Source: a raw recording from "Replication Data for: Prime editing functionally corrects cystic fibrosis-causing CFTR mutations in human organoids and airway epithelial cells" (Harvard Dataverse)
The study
The authors use prime editing on cystic fibrosis-causing CFTR mutations in human organoids and airway epithelial cells, and test CFTR function with a forskolin assay. Forskolin raises cAMP, which activates CFTR channels if they are functional; fluid movement into the lumen, read as organoid size, is the measure.

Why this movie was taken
It is one of many wells deposited as example and training data for the authors' organoid-analysis software, DETECTOR, and was not chosen for what it shows. It films living rectal organoids from a cystic fibrosis donor (line 426-CF, CFTR L227R). Whether this well was edited or otherwise treated is unknown, and neighbouring wells may differ. Grey is low-magnification transmitted light (inferred from appearance), with no fluorescent marker; one panel, one focal plane, 512 x 512 pixels, so organoids at other depths are out of focus. There are 13 frames, about 10 min apart over about 2 h (inferred from the authors' stated duration; no timestamps). Pixel size, forskolin dose and addition time are not recorded; forskolin is normally added at the start. Contrast is fixed and frames are not registered, so drift is possible.

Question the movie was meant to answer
Does organoid size change during the forskolin assay in this well, and if so by how much, when and in which organoids?

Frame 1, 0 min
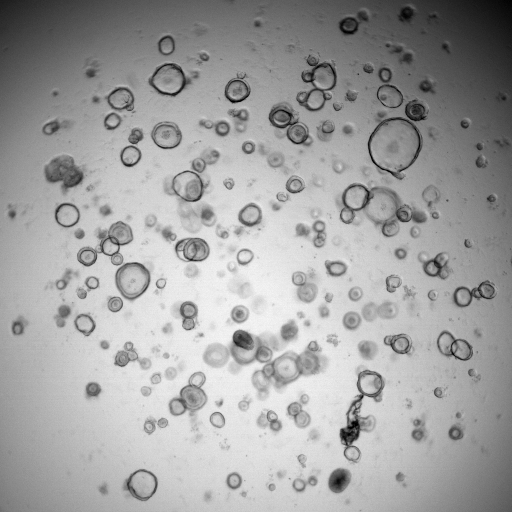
Each organoid is a closed shell of rectal epithelium grown from a patient's stem cells, probably in a basement-membrane gel. Its cells face inward, so the apical membrane, where CFTR sits, lines a sealed lumen. Forskolin switches on adenylyl cyclase; cAMP activates PKA, which phosphorylates CFTR. If the channel works, chloride and bicarbonate enter the lumen, sodium and water follow, and the shell stretches. L227R, a substitution in CFTR's first membrane-spanning domain, should largely block this step unless editing restored the protein or a drug helped it, so swelling here would read out functional CFTR.

At the start the population is very mixed. Many organoids already hold fluid: thin walls surround clear, rounded lumens, most strikingly in one large cyst. Others are small and thick-walled around a narrow lumen, and a few are dense and dark, probably packed with shed or dying cells. Dark clumps inside some lumens are probably also shed cells.

Unstimulated CF organoids often have little lumen, so these open cysts are notable. They could reflect rescued or residual CFTR, CFTR-independent secretion, culture age, or forskolin acting before imaging. One frame cannot separate these; what matters now is whether the sharply focused shells enlarge from this baseline.

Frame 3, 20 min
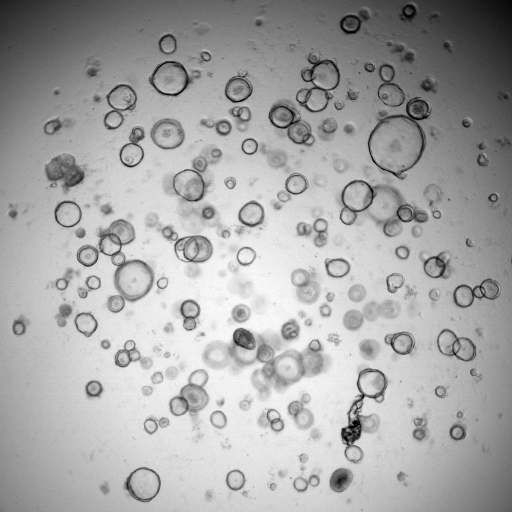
Most of the epithelial shells are now taking on fluid. Widening is visible by 10 min and continues to 20 min, so any lag is shorter than one frame interval. The largest cyst gains roughly 7% in diameter, while mid-sized and small organoids typically gain 12–18%, and a few small thick-walled ones gain about 30% or more; their walls thin as their lumens open. Scalloped outlines become rounder, as expected when luminal pressure stretches an epithelium and flattens its cells. Such a fast rise fits water following secreted ions better than cell division.

The response is uneven. The lobed dense mass and the dark oval body near the well's lower edge do not widen, probably because they lack a sealed, secreting epithelium. Two other dark bodies near the centre behave differently: they widen slightly, and paler streaks appear inside them, as if narrow or folded lumens were beginning to open. A slight focus shift after the first frame sharpens some walls, but it would not widen shells across the whole well this consistently.

This pattern fits forskolin acting through functional CFTR, which for L227R would suggest rescue. Other cAMP-sensitive transport or an osmotic shift on medium addition remains possible without a control well.

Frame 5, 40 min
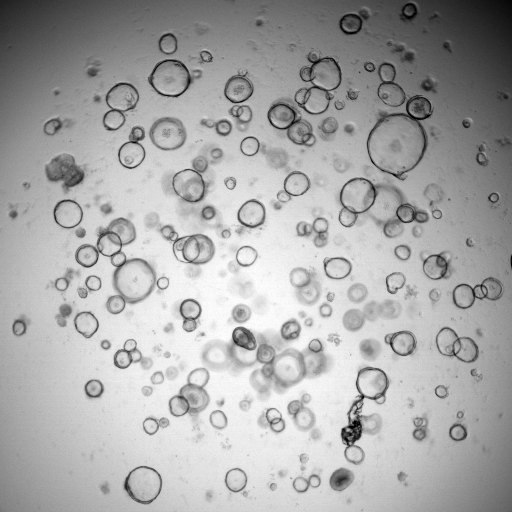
The epithelial shells are still secreting, and their lumens keep filling through both 10-minute steps with no plateau. Most sharply focused cysts gain about 9–13% in diameter over this interval, about a third more volume in the typical near-spherical case, while the largest gains about 6%. That smaller percentage need not mean weaker transport: its absolute widening resembles that of mid-sized cysts, suggesting similar fluid entry per area of epithelium.

Sustained swelling weakens the idea of a brief osmotic shift, which should settle within minutes, and fits continuing cAMP-driven ion transport. It cannot distinguish CFTR from another transporter.

The response remains uneven. Some small organoids barely grow, and one indented shell enlarges but keeps its fold. The two dark bodies near the centre are now hollowing: each widens by roughly 5% and shows a pale interior inside a darker rim, one of them with a second small pale pocket at its end. They probably had thick or folded walls around nearly closed lumens that secretion is prising open. A focus change is less likely, because the lobed dense mass keeps the same darkness and size.

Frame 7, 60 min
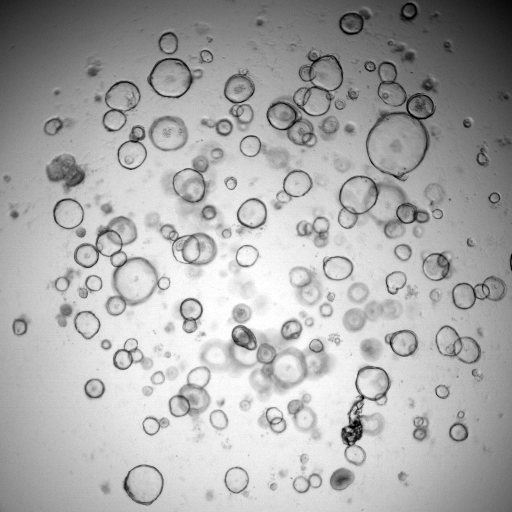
The organoids are still secreting into their lumens at an almost unchanged rate. Sharply focused cysts widen by roughly 7–9% over these 20 minutes, compared with 9–13% before, and the largest gains about 4–5%. The percentage drops in every cyst followed, but the volume added is close to that of the previous 20 minutes if the shells are near-spherical. A roughly fixed number of cells pumping steadily into a growing lumen would do this, so wall resistance, backflow between cells or weakening transport is not needed to explain the smaller percentages.

No followed cyst visibly collapses, so their epithelial seals appear to hold under rising pressure. The indented shell enlarges yet keeps its notch, perhaps because the gel or uneven cell packing restrains that patch.

The dark central organoid now has a clearer pale interior inside a defined rim and widens slightly, strengthening the idea that it is opening a lumen. The lobed mass remains unresponsive. The dark oval body near the well's lower edge does not enlarge, but its dark core keeps fading and its long axis has been slowly turning, so it is probably loose in the gel and its shading partly reflects the angle from which it is seen. Persistent swelling still fits cAMP-driven secretion, without identifying CFTR as the channel.

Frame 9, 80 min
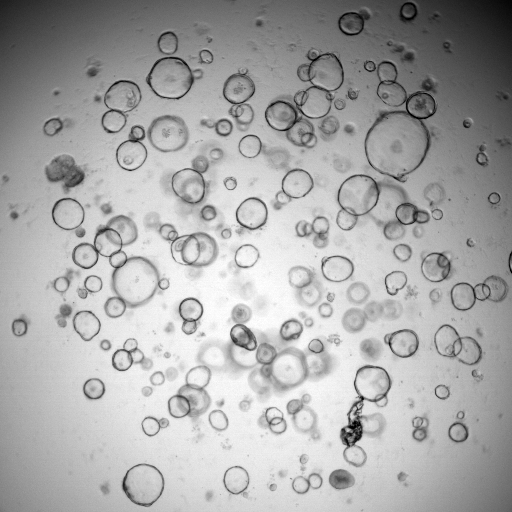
The organoids are still pumping fluid inward, with no general plateau, but two small cysts now lose fluid suddenly. Between 60 and 70 min a small cyst touching the large cyst on the left side of the well becomes about a sixth narrower with a thicker wall, and another, squeezed against a swelling neighbour in the upper cluster, shrinks by a similar fraction. Their neighbours keep growing, so a local rupture or junction failure is likelier than a change in the medium or in forskolin's action. In other organoids, a shell that fills past a limit can break open and deflate, and small ones do so most readily (PMC7903752).

Elsewhere, most sharply focused cysts widen by another 6–7% over these 20 minutes, and the largest by about 4%. The volume gained is again close to that of earlier steps, as expected if each cell keeps moving fluid at a constant rate. Adding up the steps, the largest cyst is nearly a quarter wider than at the start, or about 1.9 times its volume if near-spherical.

The notched shell keeps its fold, so any local restraint persists. The dark central organoid continues to hollow, slowly now, and its dark neighbour has a clear lumen with only a small clump left inside. The lobed mass remains unresponsive. The dark oval body does not enlarge; it turns noticeably between 60 and 80 min.

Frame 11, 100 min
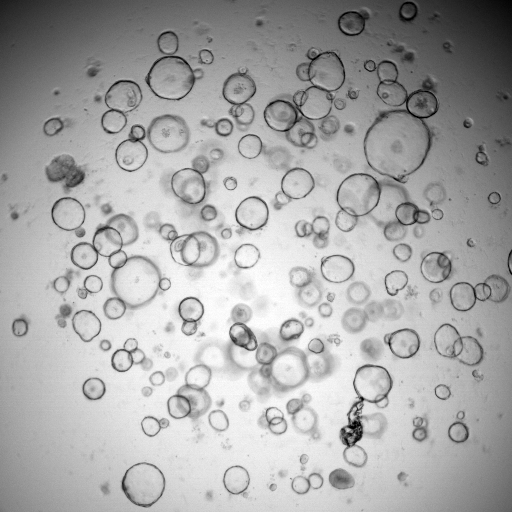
The organoids are still secreting inward without a plateau. Most sharply focused mid-sized cysts widen by about 4–5%, only a little less than a constant volume inflow would predict, so transport shows no strong sign of running down. The largest gains about 3%, making it roughly a quarter wider than at the start and about double its volume if near-spherical.

No followed cyst leaks abruptly in this interval. The small one that deflated beside the large left-hand cyst is widening again, so its epithelium has probably resealed and kept pumping. The one squeezed in the upper cluster stays small, so it may still leak or be held by its neighbours.

Swelling is widespread among clear-lumened organoids. In earlier editing of CF organoids without selection, only occasional repaired organoids swelled and unrepaired ones did not (PMC8356249). The pattern here therefore fits better with a corrected clonal line, a drug acting on every cell, or residual CFTR activity. CFTR-independent transport cannot be excluded, but colonic epithelium from patients with severe CFTR defects shows a negligible response to forskolin (PMC10531629).

Some small cysts barely widen, perhaps because they transport less per cell. The notch persists and the lobed mass remains unresponsive. The dark oval body does not enlarge, while the dark central organoid keeps its pale, rimmed interior, consistent with an opened lumen.

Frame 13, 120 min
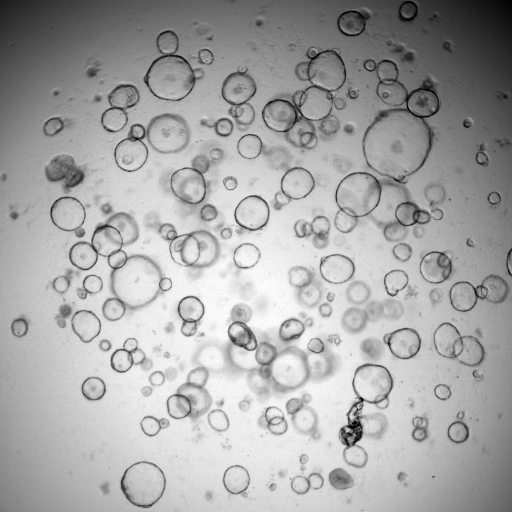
Most organoids are still secreting: sharply focused mid-sized cysts widen by roughly 3–5% and the largest by about 3%, still without a plateau. Now three more shells lose fluid, two of them larger than the small cysts that deflated earlier, so failure is no longer confined to the smallest.

The cyst with a clump in its lumen, toward the upper left, is intact at 110 min, but by 120 min it is about a fifth narrower, roughly half its volume if near-spherical, with a thicker, crumpled wall. A mid-sized cyst in the lower left shrinks by a similar fraction in the same step, and a small one wedged between two neighbours near the right edge loses about a quarter of its width by 110 min. Ion transport reversing in single organoids would probably be slower, and neighbours keep swelling, so local rupture or junction failure under pressure is likelier. The wall then recoils around the fluid that remains. Such a leak can be temporary: the small cyst beside the large left-hand one has now refilled to about its width before deflating.

These losses would make a well-wide size average understate secretion. The dense lobed mass and dark oval body still do not enlarge, and CFTR's role remains unproven without a control.

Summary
Each organoid is a closed rectal epithelium around a sealed lumen. Forskolin should raise cAMP, which drives apical anion secretion; sodium and water follow, and the shell inflates. The donor's L227R CFTR would be expected to block this, yet most clear-lumened organoids here swelled.

At 0 min many already held fluid. Widening was visible by 10 min and was strong by 20 min. By 40 min scalloped, thick-walled shells had become rounder and thinner-walled, and two dark bodies near the centre were opening lumens. Filling continued through 60 and 100 min, with percentage gains falling as the lumens grew. By 120 min the largest cyst was about 30% wider (just over twice the volume if near-spherical), and a large cyst near the lower edge was about 50% wider (over three times).

Some small shells slowed late, the lobed mass stayed the same size, and a notched shell enlarged but kept its fold. Five organoids shrank abruptly, two small ones between 60 and 70 min and three between 100 and 120 min, probably through local leaks, while most neighbours held or grew. One of the early two refilled by the end.

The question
Yes, size changes. The movie answers this clearly for sharply focused cysts and partly for the whole well. Comparing 0 and 40 min shows the onset, with about a quarter more width in the typical focused cyst; 60, 100 and 120 min show continued growth without a general plateau. Among 28 focused cysts that did not deflate, the median outer width rose by nearly 60% by 120 min, with most between 40 and 70% and two small ones about doubling. The dense lobed mass and dark oval body do not enlarge, and five cysts deflate along the way. Out-of-focus organoids cannot be measured reliably, and widths of small thick-walled shells at 0 min are the least certain. Two other wells of the same line also swell widely, so this well is not an exception, but their treatment is unknown too. The movie does not show whether CFTR causes the swelling, or why it would work: there is no unstimulated or CFTR-inhibited control.

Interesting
1. Cysts deflate suddenly, and one recovers. Two small cysts shrink between 60 and 70 min, a wedged one by 110 min and two larger ones between 110 and 120 min. The shrinkage is clear, and one early case regains its former width by 120 min; rupture followed by resealing is a guess, though break-and-refill cycles are known in other organoids, especially small ones (PMC7903752). Faster imaging with a dextran in the medium or lumen, plus a labelled junction protein, would distinguish leak from absorption.

2. Volume inflow looks nearly constant for about 80 min and only slightly lower afterwards, and is roughly similar per unit of starting wall area in the largest and lower-edge cysts. This could mean a fixed number of cells pumping steadily, so falling percentage growth need not mean weakening transport. Confidence is moderate, because volumes come from single-plane widths. Three-dimensional imaging with nuclear counts, and CFTR inhibitor or bumetanide added midway, would test it.

3. The dark oval body becomes steadily paler without enlarging, and its long axis turns by roughly 85 degrees over the movie. The turning means that some of the paling may come from viewing it at another angle; loosening or hydration inside it is also possible. By contrast, the two dark bodies near the centre hollow and widen, so darkness at the start does not by itself mark a dead organoid. Confidence is low for the oval body's cause. Z-stacks with viability and actin stains would show whether it has a living, sealed epithelium.

